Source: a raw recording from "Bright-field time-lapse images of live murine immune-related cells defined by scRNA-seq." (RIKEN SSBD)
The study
The depositors filmed single live mouse cells in bright field, then isolated each with an automated cell picker and profiled it by single-cell RNA sequencing, which gave its type. One set covers three cell lines (T cell, leukemia, hematopoietic progenitor); the other covers primary peripheral blood mononuclear cells (CD4+ T, CD8+ T and B cells).

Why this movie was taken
It is one of many in the primary blood set, collected to pair live images with sequencing-defined identity; it was not chosen for any event. It shows one cell typed as CD8+ T. No treatment, stimulus or control is recorded; medium, temperature and substrate are unknown. Greyscale transmitted light, Nikon Ti2-E, 20x objective, one focal plane; brightness is optical contrast and depends on focus, not a reporter. There are 30 frames, 1 min apart, 0 to 29 min. The single panel is a 32 x 32 µm crop, enlarged 4x to 0.08 µm per pixel, so fine detail is limited; contrast is fixed and no frames were dropped or averaged. The crop appears re-centred on the cell (inferred), so travel cannot be read and neighbours or debris may seem to shift. Any other cell in view is of unknown type.

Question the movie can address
What do the cell's outline, size and internal texture look like over 29 min, and do they change?

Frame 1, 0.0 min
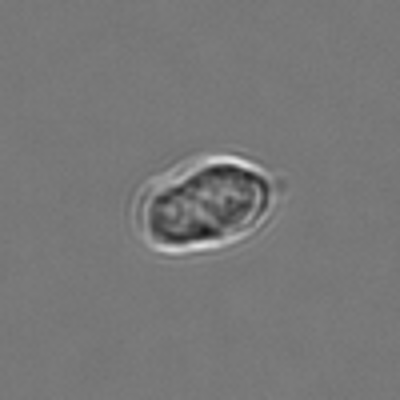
This CD8+ T cell, a blood lymphocyte that patrols for peptide–MHC class I on other cells, is already polarised rather than resting as a sphere. Its body is 10–11 µm long and nearly 7 µm wide, with a shallow indentation along one flank. Resting mouse T cells are typically rounder and about 6–7 µm across, with a large nucleus and a thin rim of cytoplasm. Holding an elongated shape generally takes an organised actin cortex: in migrating T cells, actin polymerisation pushes out the front while myosin II contracts the rear and squeezes the stiff nucleus forward.

The broader end has a smooth, curved margin with a thin band beneath it, which could be a lamella or simply diffraction at the edge, so I would not yet call it the front. The indentation probably marks cortical constriction or a bend around the nucleus; two apposed cells or a dividing cell are less likely but not excluded. The mottled interior mixes chromatin and organelles that bright field cannot separate. The outline is continuous, without blebs, which fits an intact cell.

No stimulus is recorded, so the movie asks whether this shape is stable or continually remodelled. Re-centring hides migration, leaving shape as the main evidence.

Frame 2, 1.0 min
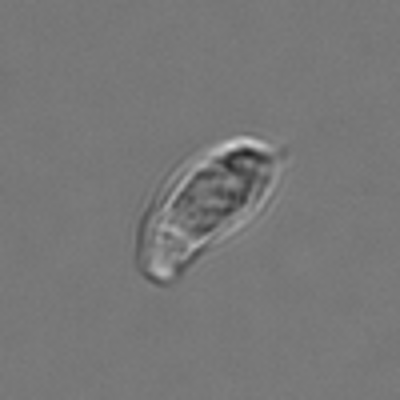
The T cell has stretched from about 10 to 14 µm in one minute, drawing out a narrow extension at one end while the rest stays a broader body. A passive sphere would not do this, so the cortex is being actively remodelled. The likeliest reading is a hand-mirror shape, in which myosin II squeezes the rear into a uropod as actin extends the broader front. The extension's contrast is reversed, pale inside with a dark rim, so it probably sits at a different height from the body; in other migrating T cells the uropod often lifts off the surface. A new protrusion at that end remains possible, since re-centring hides the direction of travel.

The mottled oval in the body is probably mostly nucleus, with organelle-containing cytoplasm in the extension. The flank indentation has smoothed out and the body now looks continuous, which weakens the two-cell and division readings. The long axis has also swung, by turning or by reshaping.

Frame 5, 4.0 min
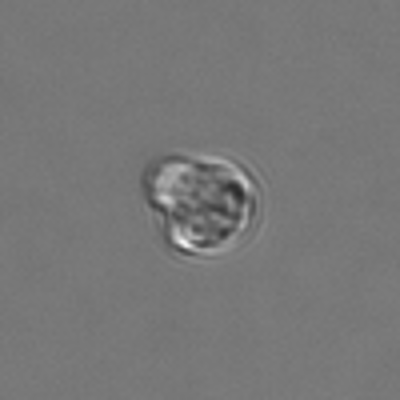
The T cell lost its polarity, rounded up, and then began to break symmetry again. By 2 min the 14 µm hand-mirror shape had become a near-sphere 7–8 µm across, which persisted at 3 min in a slightly oval form. An elongated cell tipped on end should look about as wide as its former 6 µm waist, so the wider outline favours true rounding, but the margin is under 1 µm on the oval's narrow side and tilting could contribute. Probably the extension let go or retracted and cortical tension, from myosin II pulling on actin, drew the body round.

By 4 min the cell has pushed out a smooth, pale lobe about 3 µm wide, bounded by a notch, so the round state was brief. It could be an actin-driven pseudopod or a pressure-driven bleb; one-minute sampling cannot separate them. A dark patch lies roughly opposite it, as one did opposite the earlier extension, hinting at a retained axis if it is the same structure.

The complete loss of the earlier extension weakens my reading of it as an established uropod.

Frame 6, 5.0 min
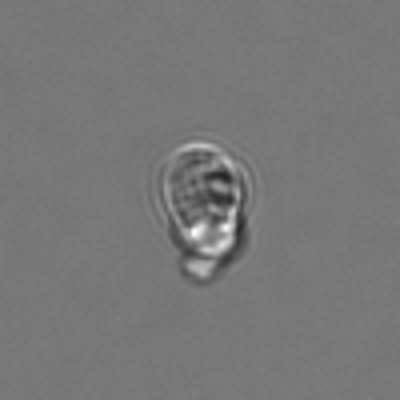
The T cell has repolarised within a minute, going from a lobed, nearly round body to a tapered one about 11 µm long and 6 µm wide, slightly narrower than at the start. This supports a cortex that repeatedly builds and loses an axis. The 4 min lobe is no longer at its old site. Instead, a pale knob 2–3 µm across projects from the narrow end, beyond a sharp constriction.

The protruding site has shifted by about a third of a turn, while dark material, now two bars, has stayed along roughly the same flank. If it is the same structure, the lobe probably retracted and a new one formed, though rolling is possible. The dark bars still lie in the half of the cell away from the protrusion, at roughly the same angular distance as at 4 min, so my suggested retained axis is neither confirmed nor excluded.

The mottled region, probably mostly nucleus, fills the broad end, with paler, probably cytoplasmic material toward the knob. This resembles the 1 min hand-mirror shape, so a short-lived uropod is plausible again, but a bleb pushed out by cortical contraction fits too.

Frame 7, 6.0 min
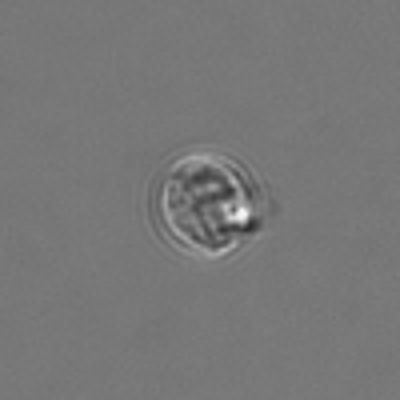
The T cell has contracted back toward a rounded shape, ending its second elongated phase within about a minute. The body is now a compact oval of roughly 8 by 7 µm, down from 11 by 6 µm. The formerly narrow end has a smooth, thin rim with no knob, so the cortex has probably pulled that cytoplasm back in. Stretching at 1 and 5 min, each followed by rounding a minute later, suggests unstable polarity, though two episodes do not establish a rhythm.

Rounding is incomplete: a small, strongly refractile spot and a dark stub 1–2 µm long now sit on one flank, roughly a quarter turn from the old knob. They could be a new protrusion, or the old one shortened and carried round as the cell rolled or tilted; the rearranged interior does not decide between these. Such rapid loss or relocation favours a transient bleb or weakly anchored rear over a stable uropod. The rest of the outline remains smooth, without widespread blebbing that would suggest a dying cell.

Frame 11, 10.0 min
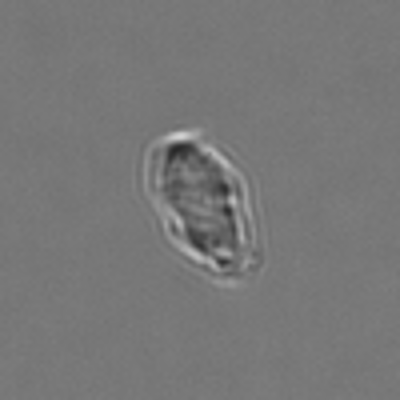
The T cell first completed its rounding, then broke symmetry again and ended in a new, whole-body elongation. At 7 and 8 min it was nearly spherical, about 7–8 µm across. The 6 min stub was gone from its flank by 7 min, so that was probably a transient protrusion that the cortex pulled back in. A small frill at another site at 7 min had gone by 8 min.

By 9 min the still-round body had sent out a blurred tail about 5 µm long, probably at a different height, on roughly the side where the frill had been. By 10 min this tail had been absorbed, and the body stretched to 12–13 by 6–7 µm along a strongly rotated axis. Its outline now covers clearly more area than at 8 min, with a pale margin around an evenly textured core. This suggests flattening and spreading, perhaps by actin-driven lamella formation with better adhesion, though focus could broaden the rim.

Stretching at 9 min was not followed by rounding, which breaks the earlier alternation.

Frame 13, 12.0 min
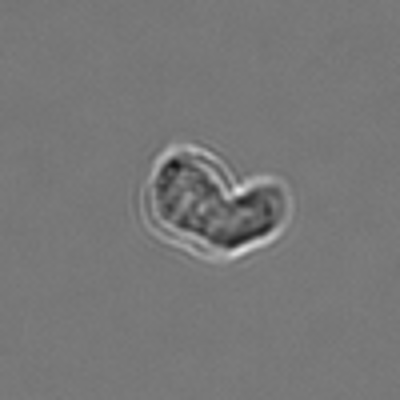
The T cell rounded up once more, then bent into a bean shape, so its polarity again collapsed and re-formed within two minutes. At 11 min it was a smooth, nearly round body, about 7 by 8 µm, without the pale margin seen at 10 min. The spreading I suggested then was therefore not stable, and any adhesion behind it was probably weak. Tilting of the elongated cell onto its end is harder to exclude this time, since its waist was already 6–7 µm.

By 12 min the cell is about 11–12 µm long, with a broad body joined to a lobe 4–5 µm wide. The lobe's interior is dark and textured like the body, unlike the pale knobs at 4 and 5 min, so it probably holds organelle-rich cytoplasm or part of the nucleus and is less likely a fresh bleb. Local actomyosin contraction could form the sharp notch, or the cell may simply bend as the lobe extends sideways. The notch cuts one flank only and the interior is continuous, arguing against a division furrow.

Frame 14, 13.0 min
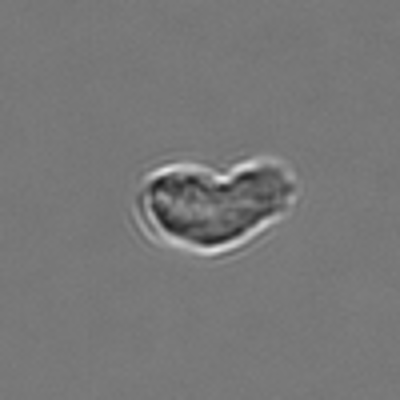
The T cell has kept its bent, elongated shape for a second minute while straightening and passing more of its volume into the lobe. It is now about 12 µm long. The notch is wider and shallower, and lies nearly 6 µm from the lobe's tip instead of about 4 µm, while the body beyond it has become smaller. The lobe has therefore lengthened at the body's expense. Probably actin extends the lobe while cortical contraction drives cytoplasm, perhaps with part of the nucleus, past the constriction. In other migrating lymphocytes, a constriction shifts rearward along the cell in this way as the cell advances. That would make the lobe the front, but simple unbending could also displace the notch, and re-centring hides travel.

The lobe's tip has changed from smooth to ragged, with small dark points breaking its rim. These could be ruffles or short filopodia at a front, or retraction fibres at a rear. The pale margin has largely gone from the body's flanks, remaining mainly at the broad end, so the flanks have probably drawn in or changed height.

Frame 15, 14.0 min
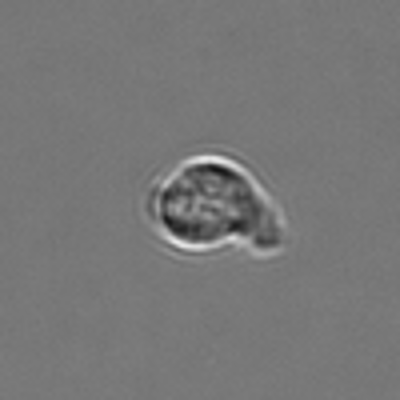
The T cell has reversed the transfer I described at 13 min, gathering most of its volume back into the broad end and leaving the lobe as a small tail. The body is now a rounded oval of about 7–8 by 7 µm, with a blurred stub 2–3 µm wide, where the lobe had been nearly 6 µm long. This weakens my reading of the lobe as an advancing front. It now looks more like a retracting protrusion or a rear being drawn in, which favours retraction fibres for its ragged tip, though a front that collapsed would look similar.

The notch now cuts the opposite flank, so the tail has probably swung across or the cell has rolled about its long axis; a fixed constriction travelling along the cell does not fit. The coarse mottling fills the body and is probably mostly nucleus, with cytoplasm in the tail. A faint crescent persists at the broad end, opposite the tail, either a thin lamella or edge diffraction.

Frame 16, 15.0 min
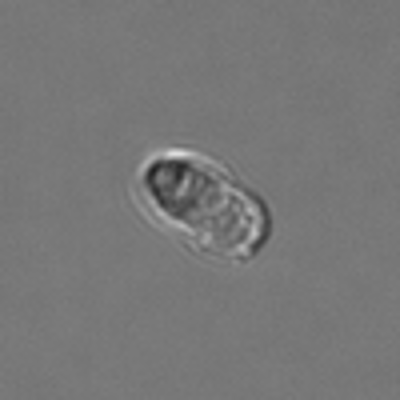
The T cell has kept its long axis while reshaping along it, turning a rounded body with a small tail into a capsule about 11–12 by 6 µm. Since 12 min that axis has stayed within about 40° and the lobed or tailed end on the same side, the longest the cell has held a direction so far, although its outline changed every minute. The constricted tail has disappeared into a broad, rounded end. The cortex has therefore probably relaxed its constriction and let cytoplasm flow back into that end, possibly helped by actin-driven widening. This weakens my 14 min reading of the tail as a rear being drawn in, although rolling or a reversal of polarity could also place a broad end there.

The two halves now differ: one is dark and compact, the other paler and finely textured, with a dark crescent about 1 µm wide around its tip. The paler half may be thinner and spreading behind a lamella, as I suggested at 10 min, but a tilted cell with its ends at different heights would also reverse the edge contrast. The nucleus cannot be assigned confidently to either half. The crescent opposite the tail has gone, so it was not a stable front.

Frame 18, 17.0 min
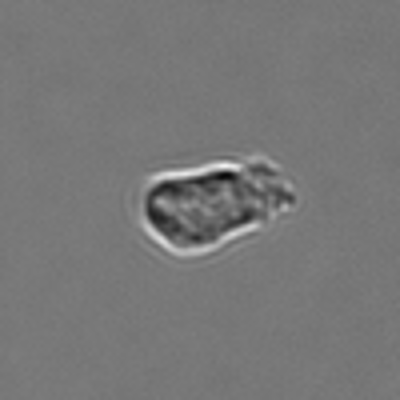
The T cell rounded up completely by 16 min and re-extended by 17 min on roughly the same side as before, within about 40° of its 15 min axis. The 12 by 6 µm capsule became a near-circle 7–8 µm across, wider than its former waist. Those dimensions fit a similar volume drawn into a sphere, which favours cortical rounding over simple tipping. The dark and pale halves also disappeared, so that visible difference was not lasting, yet the return to the same side suggests that some internal asymmetry or a local attachment outlived the round state. A bright cleft at one edge of the round cell was probably a membrane fold or shallow lobe.

By 17 min the cell is again about 12 µm long, with a smooth body and a ragged, multi-stranded protrusion 3–4 µm long. Mottling fills the body, so the nucleus probably stays there, with mainly cytoplasm and membrane in the protrusion. A rounded, nucleus-bearing body with a cytoplasmic tail 3–5 µm long is how a T cell uropod is described, while ruffles and small filopodia mark the front (PMC2276041). The protrusion's size and position fit a folded uropod, its raggedness a ruffling front; with travel hidden, I cannot choose between them.

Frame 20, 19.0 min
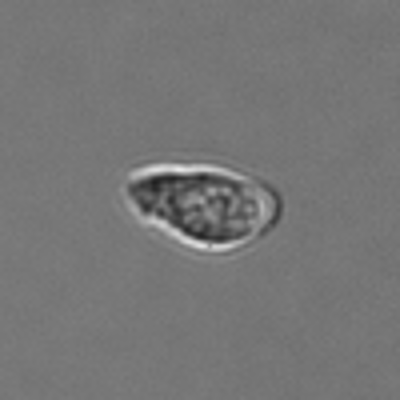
The T cell has held one long axis, within about 25°, for the three frames from 17 to 19 min, and that axis lies close to the one it kept from 12 to 15 min before rounding once. By 18 min the strands had given way to a smooth-edged lobe about 4 µm long, joined to the body by a neck, while the opposite end narrowed to a point. By 19 min the neck is gone and the lobe's end is wide and rounded, leaving a teardrop about 12 by 6 µm.

Coarse mottling now reaches close to the broad end. Actomyosin contraction at the narrow end may have squeezed cytoplasm, and perhaps the nucleus, past the neck, turning the protrusion into a broad front. The lobe at 18 min, with its neck beyond a nucleus-filled body, looked equally like a uropod, and that tail could instead have been drawn in while polarity reversed. A shallow indentation near the narrow end could be the neck shifted along the cell, but it may be new.

The broad tip has regained a pale band and dark crescent, as at 15 min, suggesting a thin lamella, though tilt could produce it. Re-centring leaves actual advance unproven.

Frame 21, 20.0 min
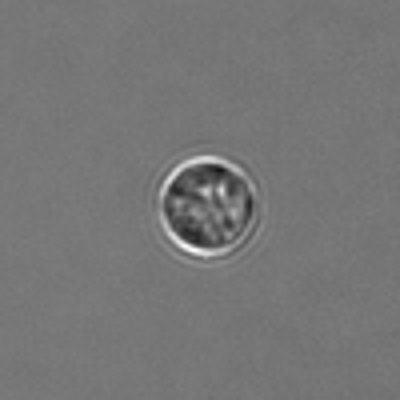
The T cell has dismantled its long axis again within one minute, collapsing from a teardrop about 12 by 6 µm to a smooth, nearly perfect circle 7–8 µm across. The pointed end, flank indentation and broad tip have all gone, so even an axis that had recurred since 12 min did not establish a persistent polarised shape. My 19 min front was therefore at best a transient, probably weakly anchored one.

A sphere of this diameter would hold about the same volume as the teardrop, so the cell need not have lost volume. Probably the tip stopped pushing or let go, and tension in the actomyosin cortex drew the body round. Rounding also lowers surface area, and T cells are known to carry extra membrane in microvilli and folds, too fine to see here. Tipping on end could contribute, though the circle is about 1 µm wider than the former waist.

Coarse mottling fills the disc without a clear nuclear boundary, and the unbroken, bleb-free outline fits an intact cell.

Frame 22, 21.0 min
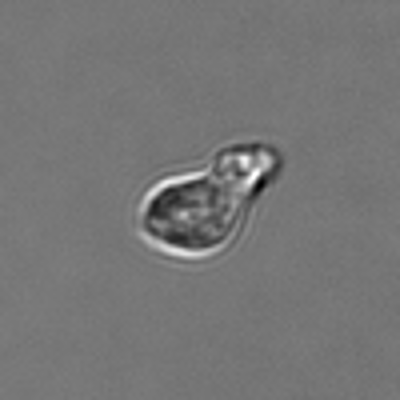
The T cell has broken symmetry again within a minute of complete rounding, sending out a lobe about 5 µm long and 4 µm wide and reaching roughly 12–13 µm overall. The body has shrunk from a circle nearly 8 µm across to an oval about 6 µm wide. Cytoplasm has therefore probably been driven from body to lobe, by cortical contraction, local actin assembly or both.

The coarse mottling stays in the body, so the nucleus probably does too, while the pale lobe likely holds cytoplasm with a few organelles or membrane folds. Its uneven interior and one sharply contrasted flank suggest a folded, actin-rich protrusion more than a smooth bleb, though a bleb that has already regained its cortex is possible.

As at 17 min, a lobe follows a smooth, round state, which favours new growth over a retained uropod. It has nevertheless emerged on the same side as the 17–18 min protrusion, about 30° round, so the site may not be random: an internal cue or a local attachment could survive rounding. Its reversed contrast, like that at 1 min, suggests a different height, so an extension hidden above or below the round cell could also have swung into view.

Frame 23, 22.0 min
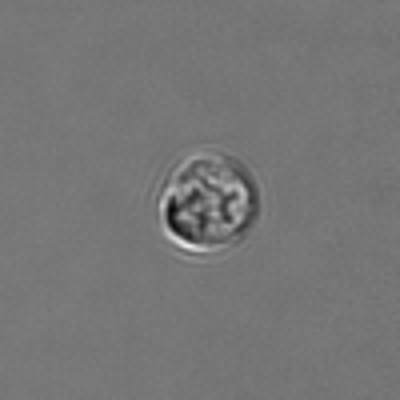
The T cell has taken back its lobe and rounded up again, so this protrusion, like most earlier ones, was lost within about a minute. The 13 µm body-and-lobe shape is now a near-circle about 8 µm across. That is wider than the 6 µm body at 21 min, so cytoplasm has probably returned from the lobe as cortical tension drew the cell round; tipping alone explains this less well.

Rounding looks less complete than at 20 min. A slight shoulder and shallow nick interrupt one edge, so the lobe may be only partly absorbed, or folded above or below the body, which keeps the hidden-extension idea from 21 min open. The paler zone inside a dark rim near the lobe's former site is weaker evidence, because smooth round cells elsewhere in this set show a similar one-sided rim. Sharp, branching dark bands now cross the interior; they could be membrane folds, nuclear indentations or chromatin edges brought into focus, and they do not show a nuclear change. The outline is otherwise intact, without blebs.

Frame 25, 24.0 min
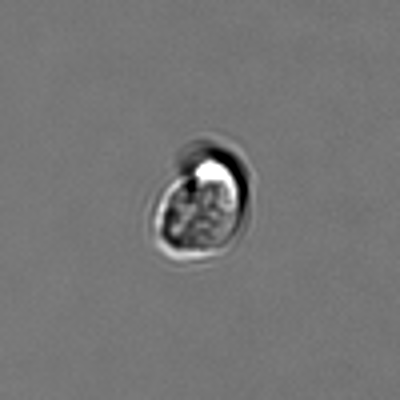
The T cell finished rounding, then broke symmetry again through a thin stub and a broad, cap-like protrusion. By 23 min the shoulder at 22 min had smoothed into a circle nearly 8 µm across, so the lobe was probably absorbed. Yet a stub about 2 µm long and 1 µm wide already projected from the side where the paler zone had been, perhaps a membrane fold, a small actin-rich protrusion or a remnant of that lobe.

By 24 min the body has become an oval about 10 by 7 µm, and a smooth, hooked cap with a notch at its base has replaced the stub on roughly that side. The stub may have broadened into it, or the cap may be new. Its very strong contrast suggests a steep, dome-like lobe at a different height, bending light like a lens, and is not evidence of denser contents. A pressure-driven bleb or a curled pseudopod would both fit. Mottling stays in the body, so the nucleus probably does too. Without widespread blebbing, this still looks like remodelling rather than death.

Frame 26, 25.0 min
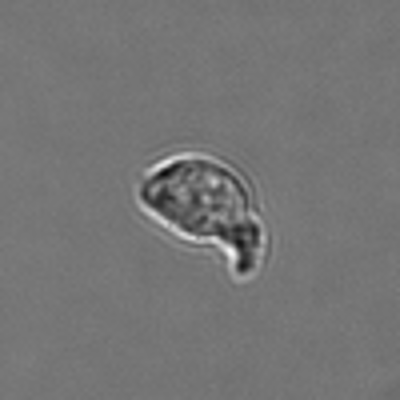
The T cell has lost its dome-like cap and taken on a bent hand-mirror shape, with a body about 9 by 6 µm and a curved tail 4–5 µm long. The tail emerges roughly a quarter turn or more from the cap's site, so the cap was probably retracted while cytoplasm moved into a new protrusion, although a raised extension swinging down as the cell rolled would look similar.

The tail is dark and granular, narrows to about 2 µm, and shares the body's edge contrast, so both now probably lie at a similar height. The coarse mottling fills the body, suggesting that the nucleus stays there and the tail holds organelles and folded membrane. In other migrating T cells, a uropod carries mitochondria and the centrosome behind the nucleus. That makes a contractile rear plausible here, with the smooth, tapering opposite end as a possible front. However, a new pseudopod also fits, and earlier tails soon vanished, so persistence is the test.

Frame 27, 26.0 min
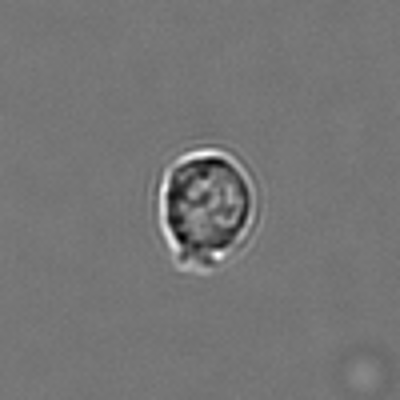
The T cell has pulled in most of its tail and rounded up, so the 25 min hand-mirror shape failed the persistence test as a stable uropod. The body has gone from 9 by 6 µm to a slightly egg-shaped 7 by 8 µm. That extra width suggests that cortical tension drew tail cytoplasm back into it, though tipping may contribute.

Retraction looks incomplete, because a ragged frill 1–2 µm long and 3–4 µm wide, with two dark points, remains on roughly the tail's side, about an eighth of a turn from its former direction. It is probably folded membrane left as the tail shortened, with a slight roll moving it round. New actin-rich ruffles are also possible, as I favoured for the ragged edge at 17 min.

Dark granular material now lines the flank beside the frill, perhaps organelles returned from the tail. Curved bands fill the rest, probably mainly nucleus, but refocusing could reveal them. The otherwise smooth outline still fits an intact cell.

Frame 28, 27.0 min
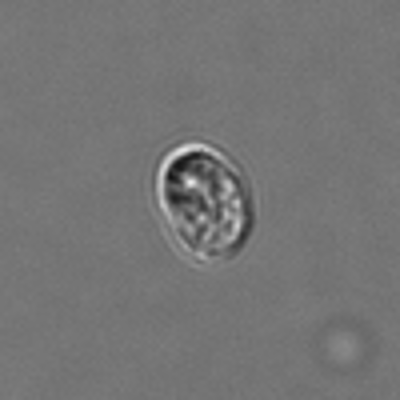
The T cell has finished absorbing its frill and begun elongating as a whole, going from an egg shape of about 7 by 8 µm to a smooth oval of roughly 9–10 by 6–7 µm. No frill, neck or separate lobe remains, so this resembles the whole-body stretching at 10 min more than the protrusions at 21 and 25 min. Quick loss of the frill favours membrane left over from the retracting tail above new ruffling, though a ruffle could have broadened into the end now there.

The two ends differ: dark granular material gathers at one, while the other, near the frill's former side, has paler, finely mottled contents. A dark crescent about 1 µm wide runs along that end and up the adjoining flank. It is poor evidence for a lamella: it follows the flank rather than crowning the tip, and the cell carried a similar one-sided rim while round at 22–23 min, so tilt or height probably explains it. The granular material could be organelles behind a nucleus, but mottling spans most of the cell and the nucleus cannot be placed. The outline remains intact.

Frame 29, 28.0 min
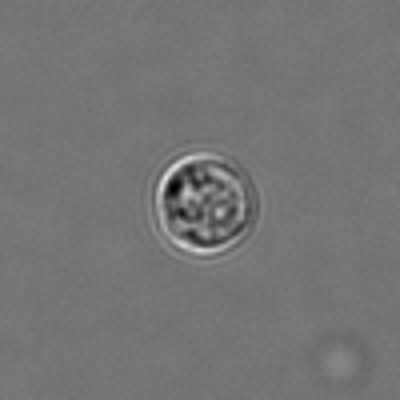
The T cell has abandoned its whole-body elongation within a minute, drawing from an oval of about 9–10 by 7 µm into a smooth, nearly perfect circle 7.5–8 µm across. A sphere of that size holds about the same volume as the oval, so cortical actomyosin tension probably reshaped the cell without losing cytoplasm. The circle is only slightly wider than the oval was, so partial tipping remains possible.

The dark crescent has faded to a thin, weak band on the same side. Because the band stays while the cell is round and has no protruding edge, it is more likely an effect of height or tilt than a lamella, and says little about a front. Dark material stays on its former flank, to within about 30°, now including a compact patch about 1 µm across. If this is the same organelle cluster, the cell contracted with little roll in the image plane.

Mottling fills the disc, without a clear nuclear boundary. The intact, bleb-free outline again favours reversible shape change over death.

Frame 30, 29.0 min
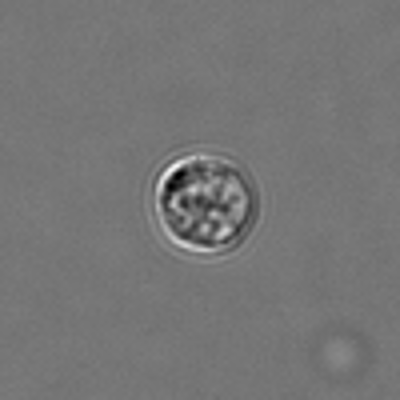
The T cell has stayed round for a second minute, a nearly circular body about 8 µm across, so the cortex is holding its tension without building a protrusion visible in this plane. Earlier round states at 2–3, 7–8 and 22–23 min also lasted about this long before symmetry broke, so this need not mean the cell has come to rest.

The interior is less still. The dark patch has lengthened to about 2 µm along the same flank, and the mottling elsewhere has partly rearranged while keeping its orientation, which favours organelle movement or a small focus shift over rolling in the image plane. The patch may therefore mark an internal asymmetry that outlasts the elongated shape. The thin band opposite it is weaker evidence, since height or tilt can give a round cell a one-sided rim.

Over the movie, the cell repeatedly elongated and returned to a similar 7–8 µm sphere. This fits reversible remodelling with little volume change and no persistent polarised shape. Yet from 12 to 25 min its protrusions kept returning to one half of the cell, so some directional bias may have survived rounding; whether the cell travelled remains hidden.

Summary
This CD8+ T cell repeatedly broke its symmetry and then lost it. In other T cells, actin polymerisation pushes out protrusions while myosin II tightens the cortex; a similar contest probably drives these changes, though neither protein is labelled here.

The cell began polarised (0 min), drew out an extension (1 min) and rounded to 7–8 µm (2–3 min). It stretched again at 5 and 10 min and rounded at 7–8 and 11 min. A bent, two-part shape at 12–13 min became a body with a tail (14 min) and a capsule (15 min) on an axis that varied by only about 40°. After one round frame (16 min), a nearby axis returned from 17 to 19 min, as a ragged protrusion gave way to a broad end, before collapsing at 20 min. Further lobes, a dome-like cap (24 min), a tail (25 min) and a whole-body stretch (27 min) were each lost within about a minute. The cell ended round (28–29 min), intact and without widespread blebbing.

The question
The movie answers this clearly for outline and partly for size and texture. The outline changes between a near-circle 7–8 µm across (2–3, 20, 28–29 min) and elongated or lobed shapes up to 12–14 µm long (1, 10, 17–19, 21 min), often within a minute. Projected size varies, but many elongated shapes about 12 by 6 µm would hold about the same volume as the sphere if roughly symmetrical about their long axis. Such estimates scatter from about 190 to 290 µm³ and tend to be higher for elongated shapes, a difference that edge uncertainty could explain. Volume therefore probably changes little, but one plane cannot prove it. The interior stays mottled and rearranges, as at 10, 24 and 29 min, but focus, tilt and rolling prevent attributing this to nucleus or organelles.

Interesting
1. The cell repolarises repeatedly without a recorded stimulus, yet no elongated state lasts beyond about three minutes. This could mean spontaneous actomyosin activity with poor adhesion. Microtubules are another candidate: T cells that lose them cannot hold a stable uropod and bleb with frequent turning (PMC2808253). I am confident of the shape changes, less of the cause. Compare uncoated and ICAM-1-coated surfaces, with and without chemokine, track uncropped positions, and inhibit ROCK or Arp2/3.

2. Protrusions differ in form: ragged at 17 min, smooth and dome-like at 24 min. The cell may use both actin-driven ruffles and pressure-driven blebs, and the tails of 3–5 µm also match the described size of a T cell uropod (PMC2276041). Confidence is low, because height alters contrast. Image labelled F-actin and membrane in three dimensions every few seconds; a new bleb should initially lack cortical actin.

3. Protrusion sites look scattered before 10 min, but from 12 to 25 min they return to one half of the cell, even after complete rounding (16, 20 min). An internal axis, a local attachment or gentle flow could cause this. Dark material often lies away from the protrusion (1, 4–5, 21 min) and stays on one flank while the cell is round (28–29 min), so an organelle cluster might mark that axis. Confidence is low: this is one cell, successive frames are not independent, and edge contrast also darkens one side. Label mitochondria, centrosome and nucleus, then test whether their positions predict the next protrusion.

